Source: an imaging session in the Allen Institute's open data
# A motor cortex neuron that fires in stillness, asked to earn water

Some neurons in the motor cortex are most active when the animal seems to be doing nothing. In this session one of them was put in charge of a water spout. Whenever it fired, the spout moved towards the mouse's mouth. Mice usually learn to drive a chosen cell within minutes, and here the success rate did climb, from 56% to 91%.

The neuron, however, became no more active. It kept firing in rare bursts, mostly when the brain lay still, and was especially likely to do so in the lull after a drink. That lull coincided with the start of the next trial, which produced a scattering of almost instant rewards. The rise in success came from an easier setting of the apparatus. What the session shows best is how this patch of cortex was organised around moving, drinking and pausing, and how little 89 rewards did to change the one cell they depended on.

## The circuit and the experiment

Layer 2/3 of the primary motor cortex combines input from sensory cortex and thalamus, and passes it to the deeper neurons that command movement. Its excitatory cells fire sparsely and are held in check by local inhibitory cells. A brain–computer interface tests how flexible this circuit is, because the experimenter decides exactly which neuron matters.

Twenty-two hand-picked cells were imaged 150 µm below the surface in a seven-month-old female mouse, head-fixed in a tube. Calcium indicators made the cells brighten when they fired. The mouse carried one indicator, XCaMP-G, in neurons with a history of expressing the glutamate transporter VGLUT2. It had also received a virus carrying another, jGCaMP8s, that is not restricted to excitatory neurons. The type of any one cell is therefore unknown.

One cell was the conditioned neuron; the other 21, in the same field of view, are called its neighbours here. Each trial began with the spout withdrawing and a tone sounding. When the conditioned neuron's brightness exceeded a threshold, the spout stepped forward about half a second later, faster for a brighter signal. If it covered 6 mm within 10 seconds, a lick released water. After a reward the apparatus waited for the neuron to stay quiet for 0.2 seconds, and the next tone came two seconds after that, whatever the cell did in between.

After about five minutes of recording at rest came 25 trials at a hard setting, 77 at an easy setting, and nine in which the spout needed more signal for the same speed. The mouse was practised at collecting water, and took it a median of 0.14 seconds after the spout arrived.

Neither running nor the pupil could be measured. The available sign of body movement is a shift of the brain in depth, typically 1 to 2 µm. Such shifts are known to accompany movement in head-fixed mice (Ryan and colleagues, 2020), and here they accompanied licking. "Moving" below means that the brain was displaced by more than half a micrometre, and "still" that it was not. A "burst" is a brightening of more than 45% above baseline, which probably reflects several spikes.

## The conditioned neuron belongs to the still state

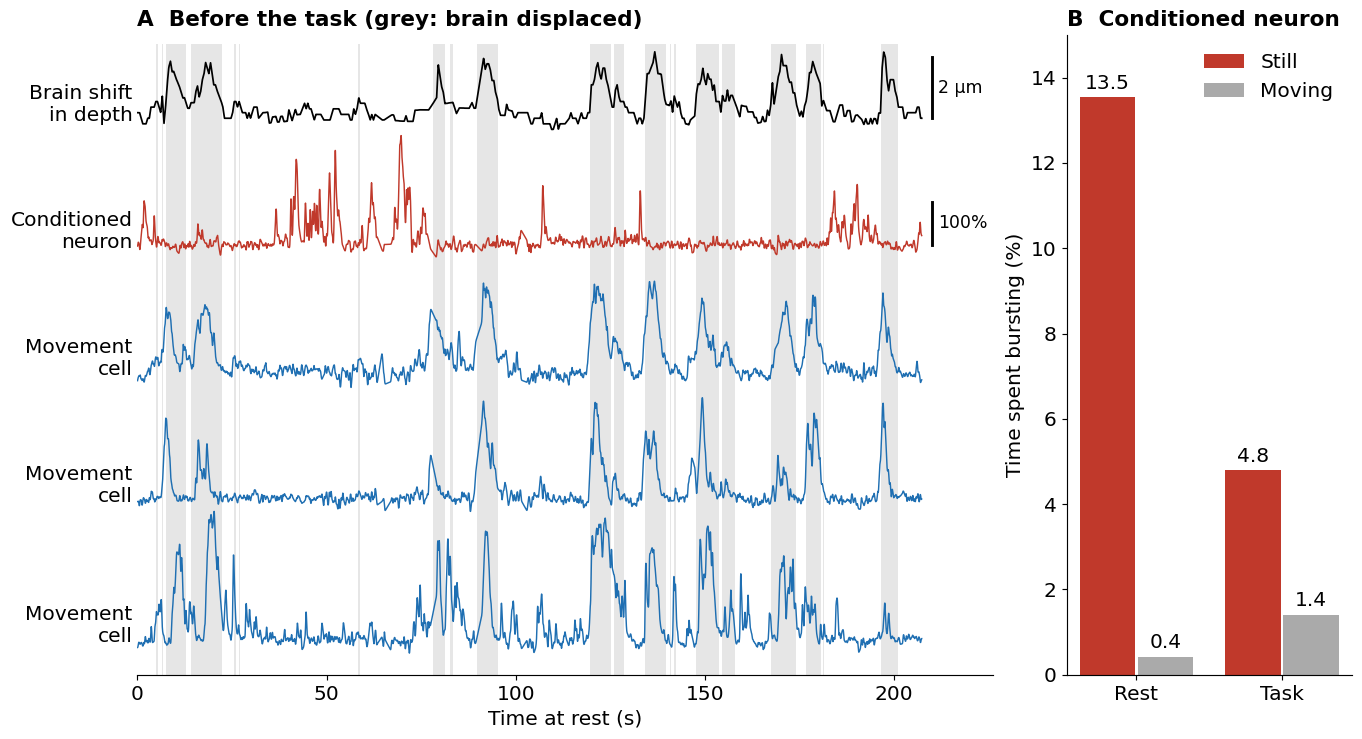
At rest the circuit alternated between two patterns. During bouts of movement, which filled 37% of the time, nine cells brightened, three of them by an average of 54 to 74%. Six cells did the reverse and were brighter in stillness. These two groups are called movement cells and stillness cells here.

The conditioned neuron was a stillness cell. It was bursting for 13.5% of still time and only 0.4% of moving time. Just one of its 20 bursts at rest began during movement, where seven or eight would be expected by chance (p ≈ 0.01, allowing for the bursts coming in a few spells). The preference carried into the task in weaker form, at 4.8% of still time against 1.4% of moving time.

A shifting brain can carry a cell out of focus, but that is a poor explanation for this one. Between bursts its brightness differed by only about 3% between the two states, far too little to hide events that often doubled it. The smaller changes in the other stillness cells, 3 to 18%, are less secure.

Suppression by movement is well known in motor cortex. In the whisker region, about half of layer 2/3 neurons reduce their firing as whisking starts (Sreenivasan and colleagues, 2016). In deeper layers, movement quietens some cells by smoothing out the large voltage swings that carry them to threshold at rest (Schiemann and colleagues, 2015). Either local inhibition or the loss of such swings could silence this neuron. The recording cannot tell them apart.

## Its bursts are rare and solitary

In 18.5 minutes of task the conditioned neuron produced 47 bursts, or 2.5 a minute. A typical burst peaked 79% above baseline and lasted a little over a second. Their sizes were very unequal: the five largest carried 43% of all the burst signal. Twice the cell went nearly a minute and a half without one.

None of the recorded neighbours joined in. During the task the neuron's correlation with each of them lay between −0.06 and +0.04, and none brightened reliably as its bursts began. The bursts were therefore the cell's own, and were not a glow spreading from the surrounding tissue. Such independence was common here. A few pairs of cells had correlations as high as 0.57, but the typical pair reached only 0.04, and five neighbours had no partner above about 0.15.

Sharing the still state evidently does not mean firing together. Stillness seems to permit a burst, while something more specific, perhaps input from a small set of unrecorded cells, triggers it. With only 21 neighbours sampled out of hundreds, such partners could easily have been missed.

## Success rose while the neuron did not change its ways

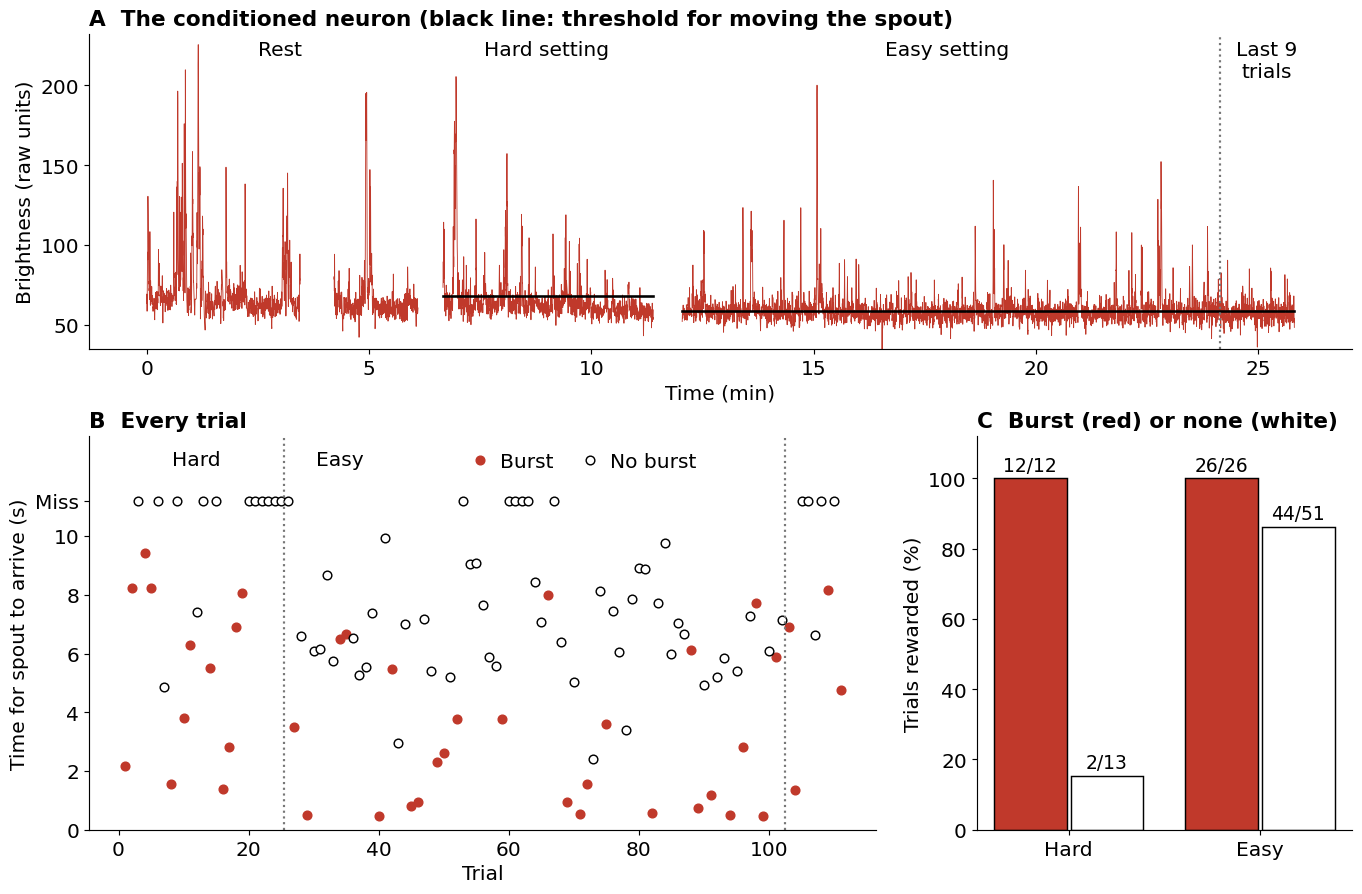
At the hard setting the neuron earned water on 14 of 25 trials, and the block ended with six misses in a row. The experimenter then lowered the threshold from about 9% above the cell's median brightness to less than 2% above it, and made the spout more responsive. Success rose to 70 of 77 trials.

No extra firing lay behind that rise. The neuron spent 4.8% of the hard block bursting and 3.0% of the remaining session. Successive thirds of the easy block contained 12, 6 and 10 bursts, and the spout arrived no sooner as the trials went on (rank correlation −0.06).

Replaying the recorded activity through a model of the spout, which reproduces 101 of the 111 real outcomes, makes the same point. The cell's baseline dimmed by 13% over the session, so a fair comparison must match its brightness across periods. With that done, activity recorded at rest, before any reward, would have won about 80% of trials at the easy setting, and activity from the hard block about 85%. Activity from the easy block would have won only 39% of trials at the hard setting, or 22% at its actual brightness.

It would be too strong to say that the task suppressed the neuron. Its time spent bursting had already fallen from 11.1% in the first rest recording to 4.3% in the second. It may simply have been chosen during an unusually lively spell. Nor did the mouse move much more in the task, 40% of the time against 37%. The dimming could have hidden some small events, but the cell still produced a burst of 250% in the easy block, as large as any at rest.

The session notes describe very slow learning; the neuron's activity shows none that can be measured. This differs from the usual result. In a larger study of this task, conditioned neurons on average roughly doubled their activity within 40 trials (Daie and colleagues, 2026, preprint).

## The easy setting made bursts nearly unnecessary

At the hard setting, water depended sharply on the neuron. All 12 trials with a burst were rewarded, against 2 of 13 without one. At the easy setting all 26 trials with a burst were rewarded, but so were 44 of the 51 without one. Nearly two thirds of the rewards in that block followed no burst at all.

The threshold now lay inside the flicker of the cell's baseline. Every upward flicker pushed the spout forward, and no downward flicker pulled it back, so it crept in by itself. In the model, pure measurement noise of the observed size can win easy trials but almost never a hard one. How many it wins depends so steeply on the exact baseline that its share cannot be separated from that of small calcium events.

A burst still bought time: the spout arrived after a median of 2.4 seconds with one and 6.6 seconds without. But its advantage in the chance of getting water shrank from 85 percentage points to 14. In the last nine trials, with the spout less responsive, the dependence appeared to return, with four of four burst trials rewarded and one of five others.

Learning from reward is generally thought to strengthen whatever activity precedes a better outcome than expected. When water comes almost regardless, a burst gains little credit. This is a plausible reason why the neuron's firing did not grow in the easy block, though it cannot explain the lack of progress in the short hard block.

## Bursts cluster in the lull after drinking

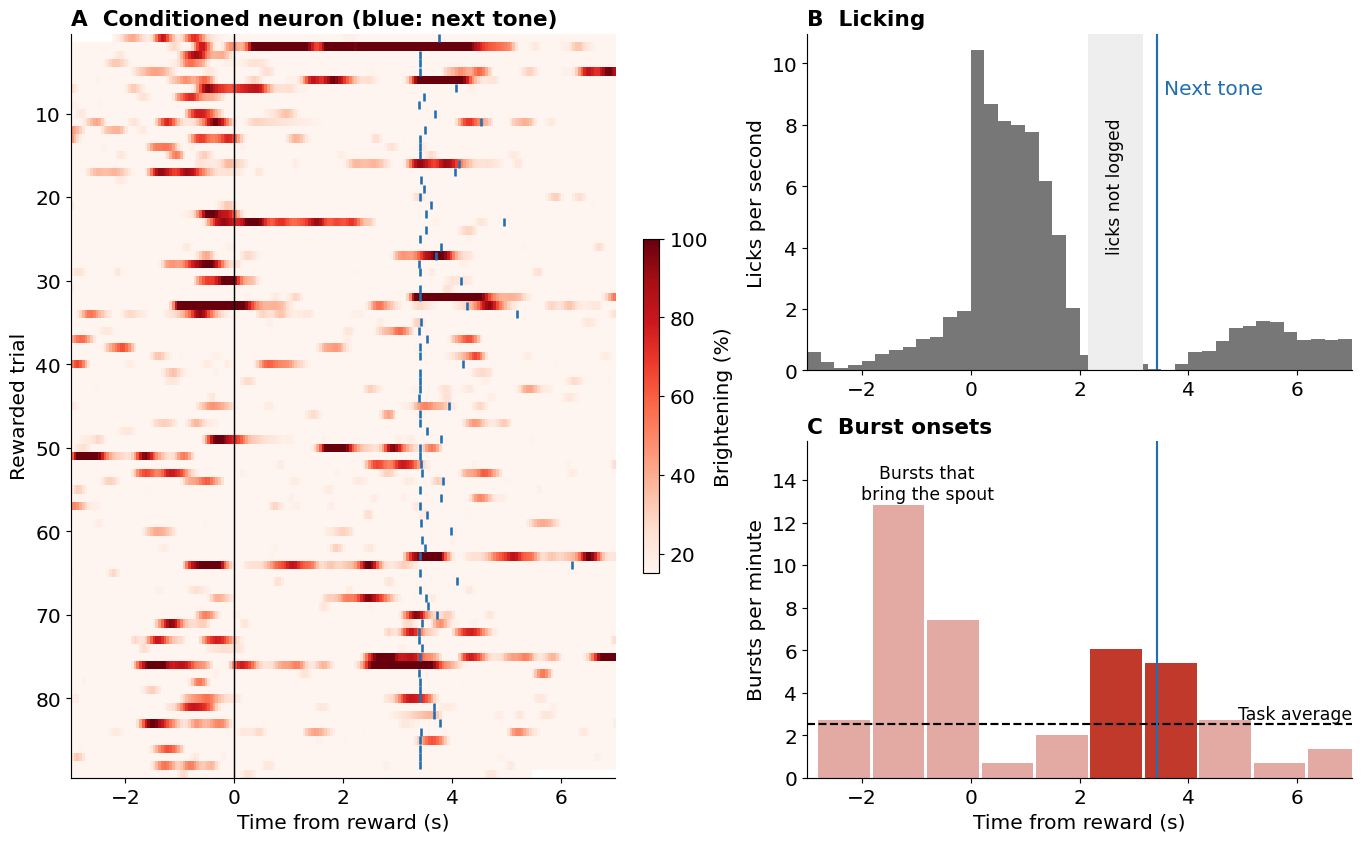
Each reward set off licking at about eight licks a second, and the last recorded lick came a median of 1.7 seconds later. Few bursts began during the drink. Then, between 2.2 and 4.2 seconds after the reward, the neuron's burst rate rose to 5.7 a minute, three times the 1.9 a minute at other times. This window made up 16% of the task but held 17 of the 47 bursts, where seven would be expected (p < 0.001, even allowing for the choice of window).

These were not echoes of a burst that had earned the water. They followed 11 of the 47 rewards that had no burst in the surrounding seconds, and 6 of the 42 that had one. Stillness explains only part of the effect: counting still moments alone, the rate was 5.3 a minute in the window and 2.4 outside it.

The next tone usually sounded 3.4 seconds after the reward, in the middle of this window. On ten trials the spout arrived less than a second after the tone, which looks like expert control. In all ten, the neuron had begun bursting 0.2 to 1.9 seconds before the tone, just after the apparatus had stopped checking that it was quiet. Trials started at random moments would have given about five such wins.

The pattern did not grow with practice. A burst followed 5 of the first 30 rewards, 6 of the next 30 and 6 of the last 29. The simplest reading is a rebound, in which the cell is released as drinking ends. The alternative is anticipation of the next trial, perhaps learned on earlier days. Only 1 of 22 trial starts that followed a miss had such a burst, which leans towards rebound, but the numbers are too small to decide.

## Drinking divides the movement cells

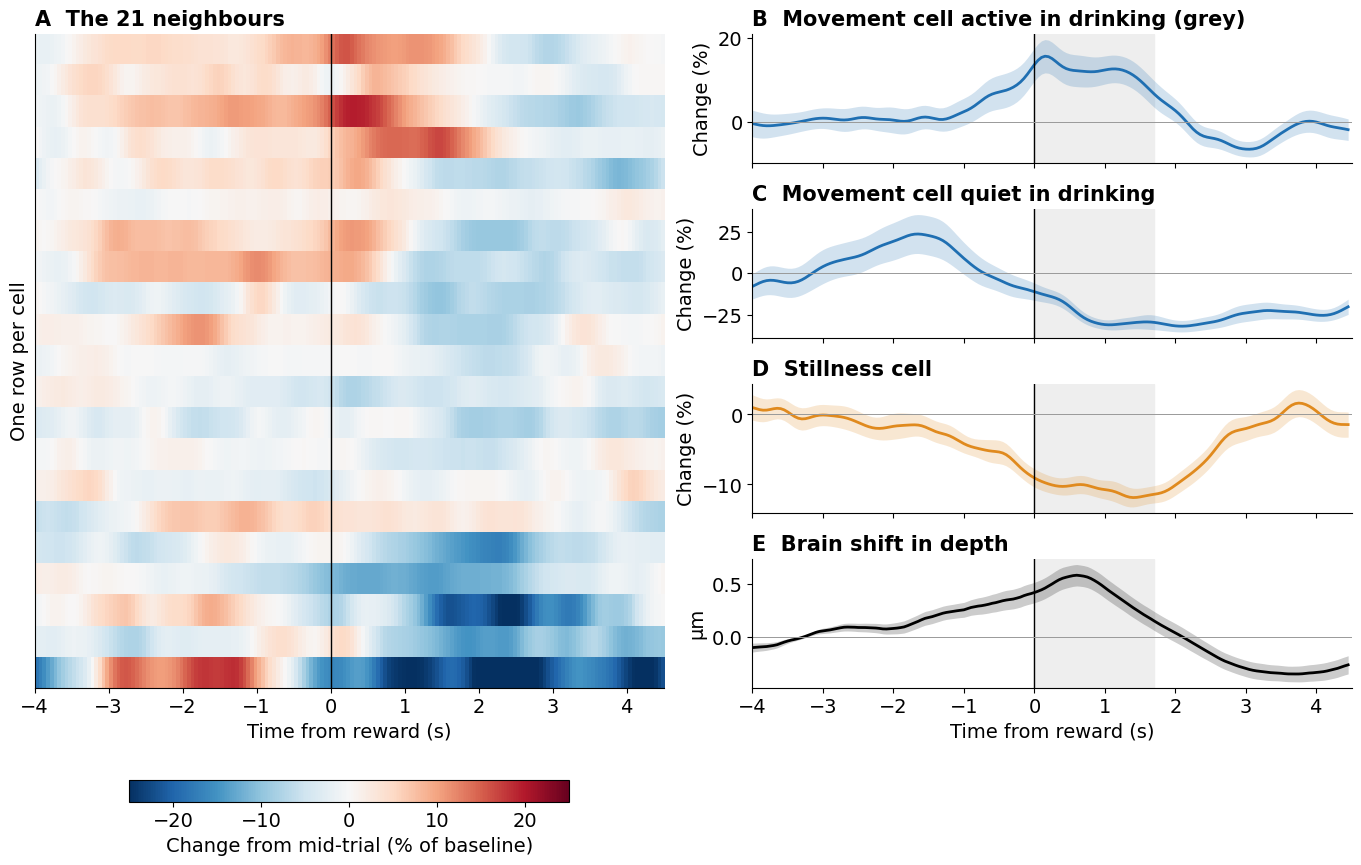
The neighbours went through their own cycle around each reward, seen most clearly on the 61 slow trials in which approach and drinking were well separated. Six brightened by 8 to 17% as the spout arrived, and two dimmed. The brain also shifted at that moment, and these responses cannot be separated from the movement.

By late in the drink the balance had turned. Ten of the 21 neighbours were below their mid-trial level and only one was above it. At least five of the ten decreases remained after allowing for brain motion. Mostly this was the trial's activity subsiding. The neighbours averaged about 7% above baseline before a trial, 13% in mid-trial and 7% again late in the drink, and only two or three fell below their pre-trial level. The end of the mouse's effort could explain this as well as the water itself.

Cells that had looked alike at rest now parted company. One strong movement cell rose with the spout's arrival and stayed up through the drink. Another was most active about a second and a half before the reward, then dropped from its mid-trial level of 41% above baseline to 11%. Their correlation fell from 0.53 at rest to 0.18 in the task. A change of focus, which should act on a cell the same way each time, does not easily explain this. Spontaneous fidgets probably combine several movements that the task pulls apart, so that one cell might follow the posture of drinking and the other a limb movement made while waiting.

When licking ended, the resting division reappeared. Four neighbours, all stillness cells, recovered by 3 to 8% from their dip during the drink, while three movement cells dimmed. The brain was settling at the same time, so part of these small changes may be a change of focus. The conditioned neuron's late bursts thus coincide with a wider return to the still state. Across all pairs of cells, the pattern of correlations in the task resembled that at rest (r = 0.67), so the task largely reused an existing organisation.

## The start of a trial reaches half the cells, but the spout's steps barely register

Within about half a second of the spout's withdrawal and the tone, 11 of the 21 neighbours brightened, by 3 to 12%, and none dimmed. Nine still did so after allowing for brain motion. The response also appeared after misses, so it was not just recovery from drinking. The responders included both movement cells and stillness cells, which suggests a shared sensory or alerting input, although some of so small a signal could come from surrounding nerve fibres.

The conditioned neuron probably received the same small push. It brightened by 3%, too variably to be sure of overall (p = 0.1), and by about 5% after misses, when bursts from a preceding drink could not obscure the change. Either is far short of a burst.

The creeping spout offered a test of feedback, because many of its half-millimetre steps came without any burst or lick. After 278 such isolated steps the neighbours brightened by an average of 0.8%, against 0.3% at nearby random times, a difference at the edge of statistical reliability. No single cell responded reliably, and none reliably tracked the spout's position before licking began, once brain motion was allowed for. The mouse probably noticed the approach, since its tongue reached the spout before water was available on about 65% of rewarded trials. In this small sample of cells, however, the moment-to-moment consequences of the conditioned neuron's signal left at most a faint trace.

## What the session suggests

The measurements describe one neuron and 21 neighbours in one mouse on one afternoon. The neuron burst rarely, without its recorded neighbours, in stillness and especially after drinking. Reward did not measurably increase its firing, and for most of the session reward hardly depended on its bursts.

Other work indicates that successful learning in this task reroutes activity present before the trial, through changed local connections, towards the cells that drive the conditioned neuron (Daie and colleagues, 2026). In that study the conditioned neuron gained activity late in the trial and hardly any before it. This neuron's bursts before the tone are therefore not the usual signature of learning, even though they won water.

One guess is that a stillness cell is hard to train, because a mouse that tries harder by moving will switch it off. Another is that the easy setting removed the reason to learn before the mouse had found a way. Keeping the threshold clear of the baseline noise, and comparing stillness cells with movement cells as the conditioned neuron, would separate the two. Lengthening the pause between trials would show whether the late bursts stay with the end of the drink or move with the tone.

